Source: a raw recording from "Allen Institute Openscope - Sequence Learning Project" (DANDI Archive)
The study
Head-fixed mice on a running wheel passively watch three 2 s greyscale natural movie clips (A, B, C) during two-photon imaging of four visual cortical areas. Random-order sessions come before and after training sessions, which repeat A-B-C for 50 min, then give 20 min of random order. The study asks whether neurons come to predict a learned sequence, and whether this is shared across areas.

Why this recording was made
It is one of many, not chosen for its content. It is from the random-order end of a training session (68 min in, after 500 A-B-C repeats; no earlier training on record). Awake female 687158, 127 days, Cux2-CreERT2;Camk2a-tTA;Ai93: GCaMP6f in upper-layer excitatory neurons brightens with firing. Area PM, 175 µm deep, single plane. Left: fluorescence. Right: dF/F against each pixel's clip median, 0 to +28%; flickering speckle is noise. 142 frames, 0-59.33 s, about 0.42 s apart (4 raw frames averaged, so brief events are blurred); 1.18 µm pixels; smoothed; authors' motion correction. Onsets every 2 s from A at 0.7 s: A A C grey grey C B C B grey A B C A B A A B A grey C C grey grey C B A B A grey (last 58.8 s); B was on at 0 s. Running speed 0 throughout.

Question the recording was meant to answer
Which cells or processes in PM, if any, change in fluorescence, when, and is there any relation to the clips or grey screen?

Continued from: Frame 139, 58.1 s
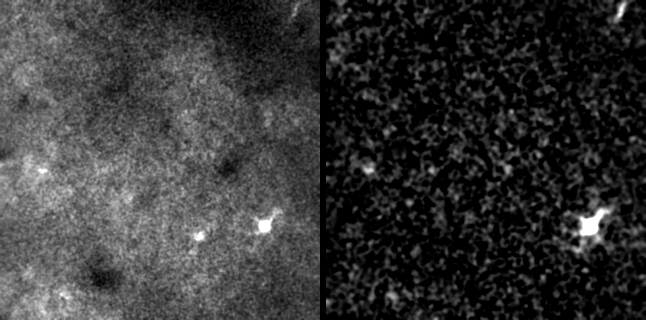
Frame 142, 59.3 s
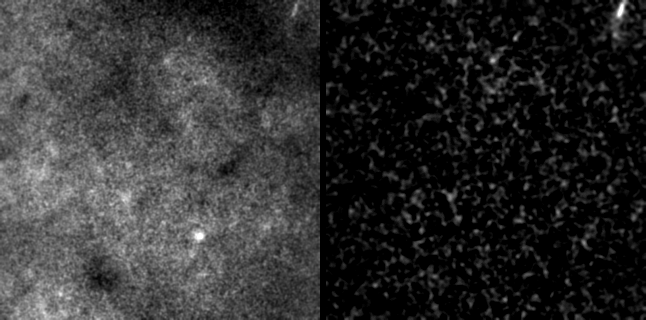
PM's strongly active neuron stops firing as A ends, and its calcium clears in a graded way. The cell body is still intense at 58.5 s (about 44%), small and weaker at 58.9 s (20%), and nearly gone by 59.3 s, while the steadily bright body stays put. Its dendrites vanish first, before grey begins. Thin dendrites generally clear calcium faster than the soma, though a slight change in depth cannot be excluded for such thin structures. The dendrites dim before 58.7 s and the body is falling by 58.9 s, so grey probably did not end the firing.

The process in the dim corner stays bright into grey, and a faint extension appears below it. It is probably a separate dendrite with prolonged calcium entry, though a focus shift could also sustain it.

No other strong firing appears 0.5 s into grey, unlike at 7.2 s, again arguing against a reliable offset response. Overall, PM shows sparse firing that varies from one presentation to the next, but it is not random with respect to the clips. The neuron right of the bright body fired only in late A. A mid-field neuron fired only in C, 0.8-1.6 s after onset, in five of seven. A lower-right site rose only in B, 0.5-1.0 s in. This is clip selectivity; whether learning shaped it, or whether any cell predicts the sequence, this stretch cannot show.

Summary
Upper-layer excitatory neurons in PM combine visual, contextual and local input, and GCaMP6f brightens as calcium enters with spikes. In this still mouse the network stayed sparse: near silence alternated with brief activity in a few sites, probably cell bodies or large dendrites. Many sites were not random, but came back at the same place and the same moment of one clip. In A, a body right of the steadily bright body fired 1.0-1.7 s after onset in three of nine presentations (27.8, 53.9, 58.1 s), twice with one at lower left. In B, a lower-right site rose 0.5-1.0 s after onset in five of seven, and an upper-left body 1.4-1.9 s after onset at 14.3, 18.5, 36.2 and 56.4 s, with partners nearby. In C, a mid-field body fired 0.8-1.6 s after onset in five of seven, most strongly at 11.8-12.2, 16.0 and 44.2 s. Grey held strong firing too (7.2-9.7, 19.4, 47.1 s), mostly in other cells. The diffuse haze averaged about 1.4% lower in grey than during clips, as visually driven neuropil would.

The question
The movie answers the question: a small set of PM cell bodies and processes changes in fluorescence, and part of that activity is related to the clips. Repeats of the same clip resemble each other at these sites far more than shuffled clip orders would give (p < 0.001 over 47 active sites, eight of them convincing individually). The responses are selective for one clip and one moment within it, but miss some presentations. In V1, natural movies are known to evoke precisely timed but stochastic spiking episodes in single neurons (PMC8397750), and this looks similar. Firing in grey shows that a movie is not required for activity, and no reliable response to clip offset appeared. The C neuron fired after grey, B or C, so it did not need the trained B-to-C order. One minute after training cannot show whether any cell learned or predicts the sequence.

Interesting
1. The steadily bright body kept high fluorescence, with only one modest rise (about 12%, 4.6-5.0 s). It could be an overfilled, unhealthy or autofluorescent cell. I am fairly sure that it differs from its neighbours, but unsure why. Nuclear filling in a depth stack, imaging at a calcium-insensitive wavelength and later histology would test this.

2. Clip-locked neurons failed in many presentations: the three neurons right of the bright body, mid-field and at lower right responded in three of nine, five of seven and five of seven. Spike threshold, brain state, arousal or eye position could gate them, and small bursts may fall below the noise; my confidence in any one is low. More repeats with pupil and eye tracking would separate these.

3. The process in the dim corner stayed bright from 58.1 to 59.3 s, while the processes near the strongly active body faded before its soma. Prolonged dendritic calcium entry or continued spiking in its parent cell could explain this, as could a focus shift; my confidence is low. Faster volumetric imaging of dendrite and soma together would separate them. The field never moved sideways by more than a fraction of a pixel and the vessel shadows varied only as noise does, but a calcium-independent red marker would be needed to exclude small movements in depth.

